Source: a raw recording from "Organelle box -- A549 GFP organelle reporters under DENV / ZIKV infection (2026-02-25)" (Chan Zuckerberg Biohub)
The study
Live A549 human lung adenocarcinoma cells, each well carrying one GFP-tagged organelle marker, were imaged in 3D every 6 h on a spinning-disk confocal in two uninfected wells, one dengue-infected well and one Zika-infected well.

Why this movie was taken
It is one of 8 fields filmed with this marker in the Zika well (D3), part of a systematic collection with uninfected (A3, B3) and dengue (C3) counterparts; it was not chosen for what it shows. Left panel: GFP-tagged NCLN, a marker for endoplasmic reticulum, as a maximum projection that may not span the whole cell depth; gamma 0.7, fixed contrast, brightest parts can saturate. Right panel: label-free phase of the same field, one plane. 0.352 µm per pixel. Only 4 frames, at 0, 6, 12 and 18 h after the first frame; filming began a few hours after virus was added, dose not given. No channel reports which cells are infected. Cells can move, divide or detach unseen between frames. No correction for bleaching, drift or focus; fields of one well may overlap and are not independent replicates.

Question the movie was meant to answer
Does the distribution or brightness of the NCLN reporter, or the shape, number or condition of the cells, change over 18 h in a Zika-infected well, and if so, when and in which cells?

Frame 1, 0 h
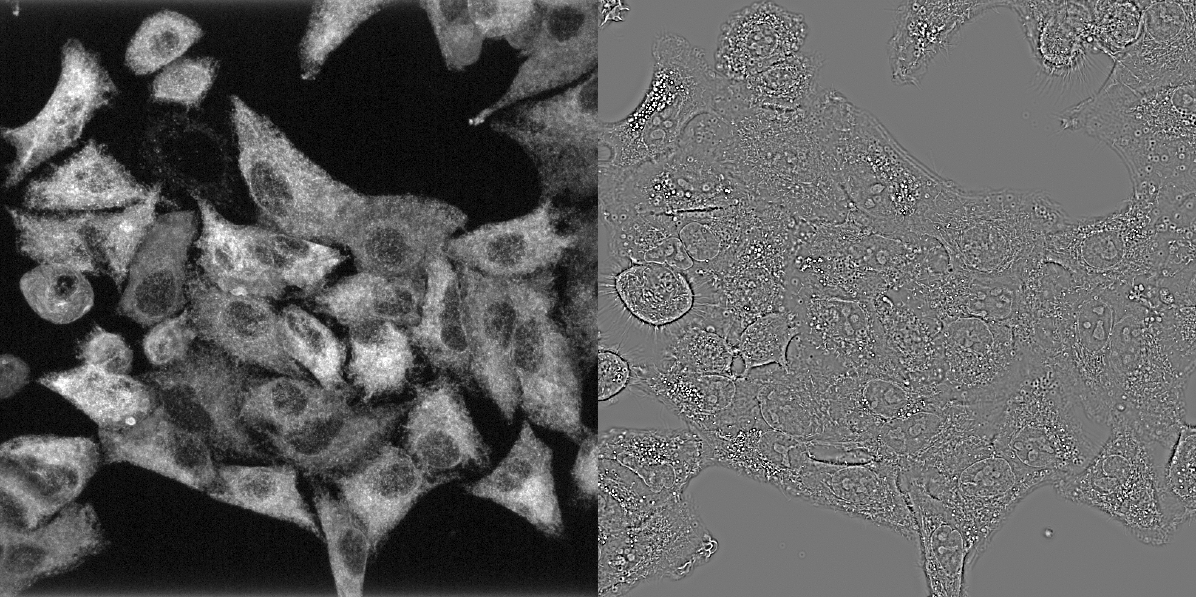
These A549 lung cells carry their endoplasmic reticulum as one continuous membrane network, running from the nuclear envelope out to the cell edge. From other work, NCLN (nicalin) sits in that membrane with NOMO and TMEM147, as part of the machinery that helps ribosomes insert multi-spanning proteins. Zika depends on this compartment: its polyprotein is threaded through the ER membrane, and its RNA is copied in pockets of remodelled ER, often gathered beside the nucleus. The experiment asks whether the reporter follows such remodelling and whether the cells survive it.

A few hours after virus addition, most cells still have a broadly spread ER. NCLN fills the cytoplasm as a fine granular mesh around darker nuclei, with no compact juxtanuclear mass common to the population. Reporter level differs widely between neighbours, and one spread cell is almost unlabelled, probably reflecting unequal expression rather than infection. Most cells are flat and attached, with nucleoli and refractile cytoplasmic granules visible in phase. A few are rounded, including one at the left edge that is ringed by retraction fibres and has a dark, NCLN-poor cavity; division, weakened adhesion or early damage could each explain it. This is an early post-exposure state, not an uninfected baseline.

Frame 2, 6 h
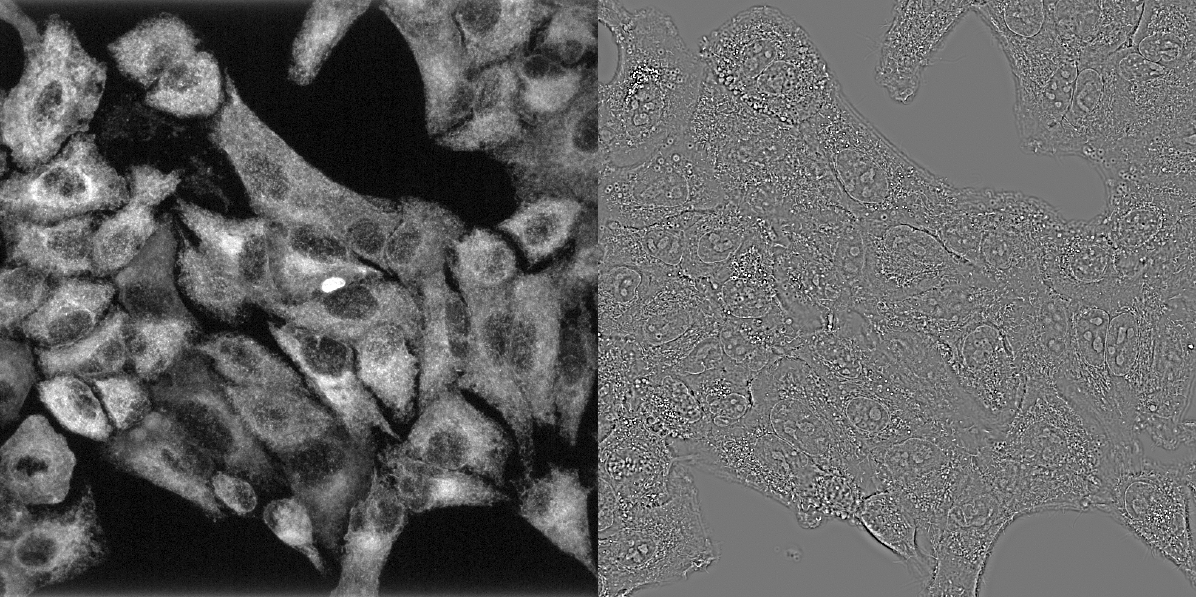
The cells stay attached and the layer becomes more crowded, with cell cover rising from about 77% to 84% of the field, so Zika exposure has not yet caused visible widespread loss. The rounded cells with retraction fibres, at the left edge and upper right, are gone, and flat nucleated cells occupy those areas. Mitotic rounding followed by respreading now fits better than early damage, though the divisions fell between frames. A small cell at the lower edge of the island is compact and coarsely granular in phase, perhaps stressed or dying.

Most ER remains a broad mesh. Several cells concentrate NCLN beside or around the nucleus, as early replication sites might, but thicker cytoplasm there could do the same, and some cells were already lopsided at 0 h. One new saturated, compact NCLN body, about 8 µm long and 4.5 µm wide, lies close to a nucleus in the middle of the island. It could be stacked ER membrane, aggregated reporter or an engulfed fragment; as a single case, it does not indicate infection. The weakly labelled territory stays dim, supporting unequal expression; its faint mesh now forms two patches, perhaps two daughters.

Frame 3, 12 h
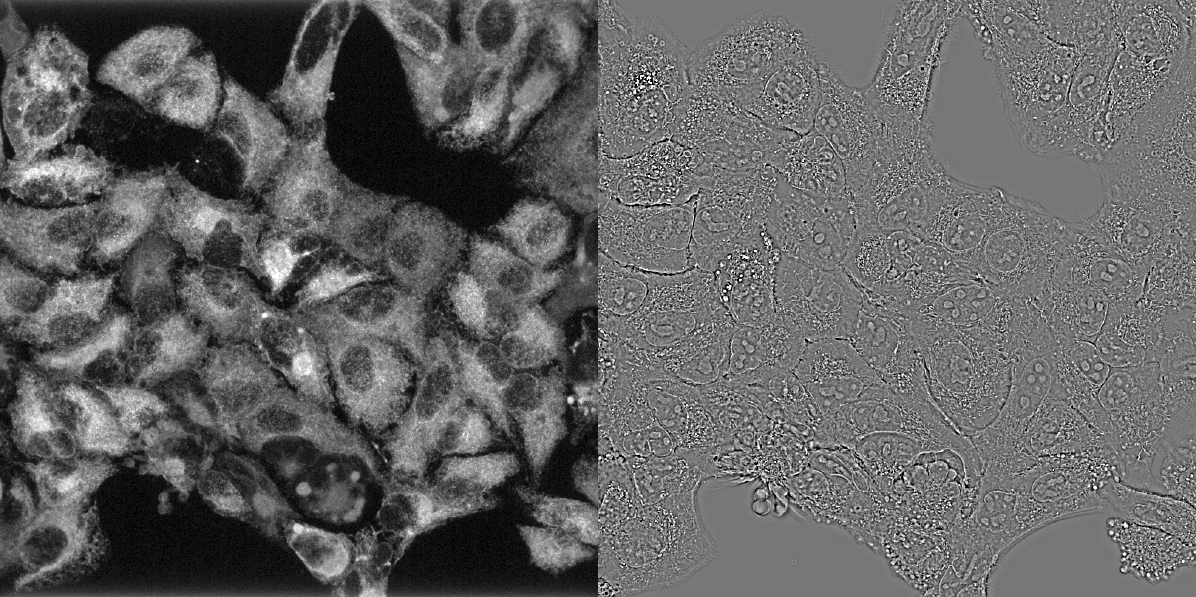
Some cells are now drawing their ER into a compact mass beside the nucleus, while most keep a broad mesh. In mid-island, two cells hold dense NCLN patches with dark cytoplasm around them, a third below them has a round dense mass against its nucleus, and several cells toward the lower left hold similar patches beside dark rounded areas. Patches at least 1.6 times brighter than their surroundings cover 3.3% of cell area, against 1.0% at 0 h and 1.9% at 6 h; three uninfected fields have 0.8–1.6% at this time. Flaviviruses are known to cluster ER and gather it beside the nucleus (PMC10754076), so early infection is plausible, though no channel shows it and thickening or rounding could add to the contrast.

Near the lower edge, where a flat, dim cell with a broad mesh lay at 6 h, a region about 40 µm across is now largely NCLN-poor, with bright round bodies inside and lobes in phase. Swollen ER vacuoles, which Zika causes in some cell types (PMC6971992), are one explanation; cell death or engulfment of a neighbour are others. Cell break-up has probably begun locally: blebs and small NCLN-bearing bodies lie at the lower edge, and bright NCLN fragments at the right margin. A bead-rimmed cell at lower right is weaker evidence, because uninfected islands have such cells too. The layer stays crowded, and a cell now bridges the upper gap. The 8 µm NCLN body is gone, and a dense patch lies close to where it was.

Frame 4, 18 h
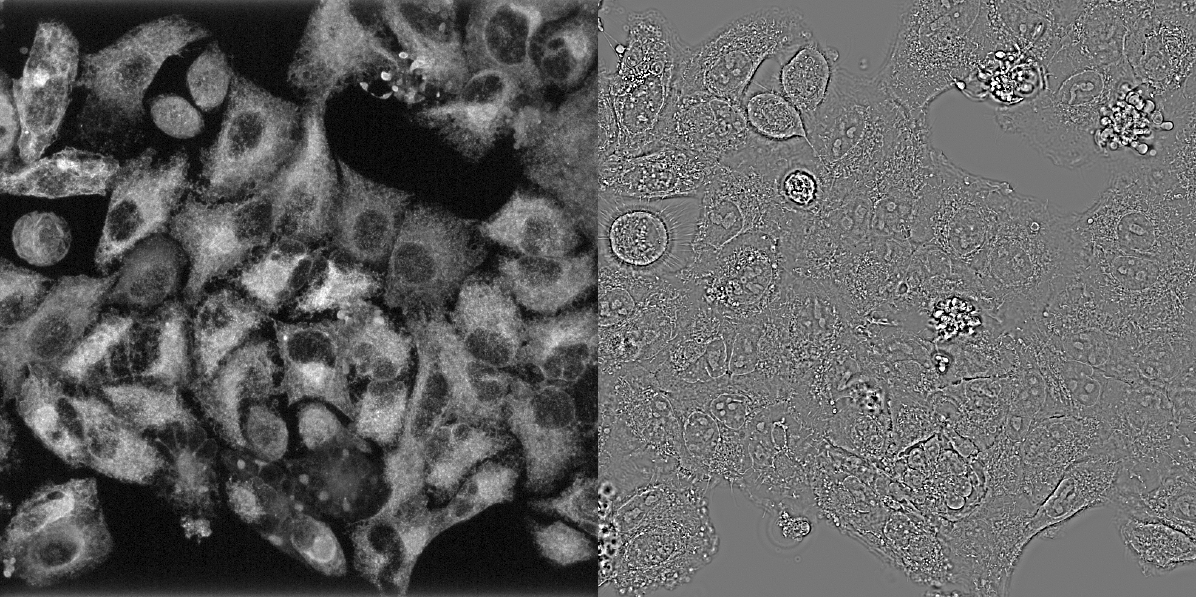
Cell death now becomes plain while neighbours keep dividing. In phase, three large clusters of refractile bodies have appeared, two beside the upper gap and one in mid-island, resembling apoptotic fragmentation. One upper cluster contains bright NCLN fragments, so labelled ER was broken up with the cell; the mid-island cluster overlies cells whose NCLN label persists, so it was extruded or settled there. A compact, unlabelled refractile body about 12 µm across lies where a weakly labelled oval cell sat at 12 h, probably that cell collapsed. At the lower edge one cell's ER is drawn into a clump with radial strands, and a blebbed, NCLN-bearing remnant lies off the island. Zika killing is plausible, although in other work A549 cells with intact RIG-I largely resisted Zika-induced apoptosis (PMC7349056); spontaneous death remains possible. A spherical cell at the left edge, ringed by retraction fibres, has its ER in curved sheets, probably mitotic; two smooth oval cells near the top look like recent daughters.

Dense NCLN masses persist in mid-island and in the cells to their lower left, covering 3.2% of cell area, so the clustering begun by 12 h has held rather than spread. Two other fields of this well reach about 4%, while three uninfected fields stay at 0.5–1.6%, one of them equally crowding. Crowding alone therefore explains it poorly, although only one Zika well was filmed. Most cells retain a mesh, and the typical signal has fallen by 9–16%, overlapping the 0–13% decline in uninfected fields. The cavity-bearing cell remains largely NCLN-poor without obvious lysis.

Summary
A549 cells spread their ER, marked by NCLN, as a continuous mesh from the nuclear envelope toward the cell edge. NCLN belongs to membrane-protein insertion machinery (PMC7505659), and Zika is known to use ER membrane for its polyprotein and replication sites. At 0 h, most cells were flat, with a broad mesh and very unequal reporter levels. By 6 h, the layer was more crowded, and flat cells occupied the areas where rounded cells had been, which suggests completed mitosis. A few cells concentrated NCLN near the nucleus, and one held a saturated compact body. At 12 h, mid-island and lower-left cells had dense juxtanuclear NCLN with darker surrounding cytoplasm, a flat dim cell near the lower edge had become a cavity-bearing, NCLN-poor one, and blebs and NCLN fragments marked the first probable cell break-up. At 18 h, the dense masses persisted, and clusters resembling apoptotic fragments appeared as a probable mitotic cell rounded up. Death was therefore local, beginning by about 12 h and plain by 18 h, within a growing layer.

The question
Partly answered. NCLN distribution changed in a minority of cells: dense patches covered 1.0% of cell area at 0 h, 1.9% at 6 h, 3.3% at 12 h and 3.2% at 18 h. Two other fields of the Zika well rose from 1–2% to about 4%, while three fields from two uninfected wells stayed between 0.5% and 1.6%, including one whose cover grew from 56% to 82%. The shift is therefore associated with the Zika well and is poorly explained by crowding alone. Typical brightness fell by 9–16%, overlapping the 0–13% fall in uninfected fields, so no reporter loss can be assigned to infection. Cell cover rose from 77% to 89%. Condition worsened locally, with cavities and blebs at 12 h and refractile clusters at 18 h; similar clusters occur in the other Zika fields, one already at 0 h, but were not evident in the uninfected fields examined. Beaded cell rims occur in both. The movie cannot say which cells were infected, and one Zika well cannot separate virus from well-to-well differences. An infection marker and more wells are needed.

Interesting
1. A cell near the lower edge was flat with a broad, dim mesh at 6 h, contains NCLN-poor cavities with labelled round bodies at 12 h, and is still dark and lobed at 18 h. This could be ER vacuolation, engulfment of a neighbour or slow death. Confidence is high in the structure, low in its cause. Filming every few minutes with membrane and lysosome dyes, then staining for Zika envelope protein, would separate these.

2. The refractile clusters differ in reporter: one beside the upper gap contains bright NCLN fragments, while the other is dim and blurred there. The small compact body near the recent daughters is unlabelled and probably came from a weakly labelled cell, so different expression can explain part of this; death stage and focus may explain the rest. Confidence is moderate. Full-depth stacks with caspase and membrane-permeability dyes would test this.

3. The saturated NCLN body at 6 h, about 8 µm long, is not recognisable at 12 h, although a dense patch then lies close to the same place. It could be stacked ER that dispersed, a cleared aggregate or an engulfed fragment. Confidence is low, from one case. Faster imaging with a second ER marker and correlative electron microscopy would help.

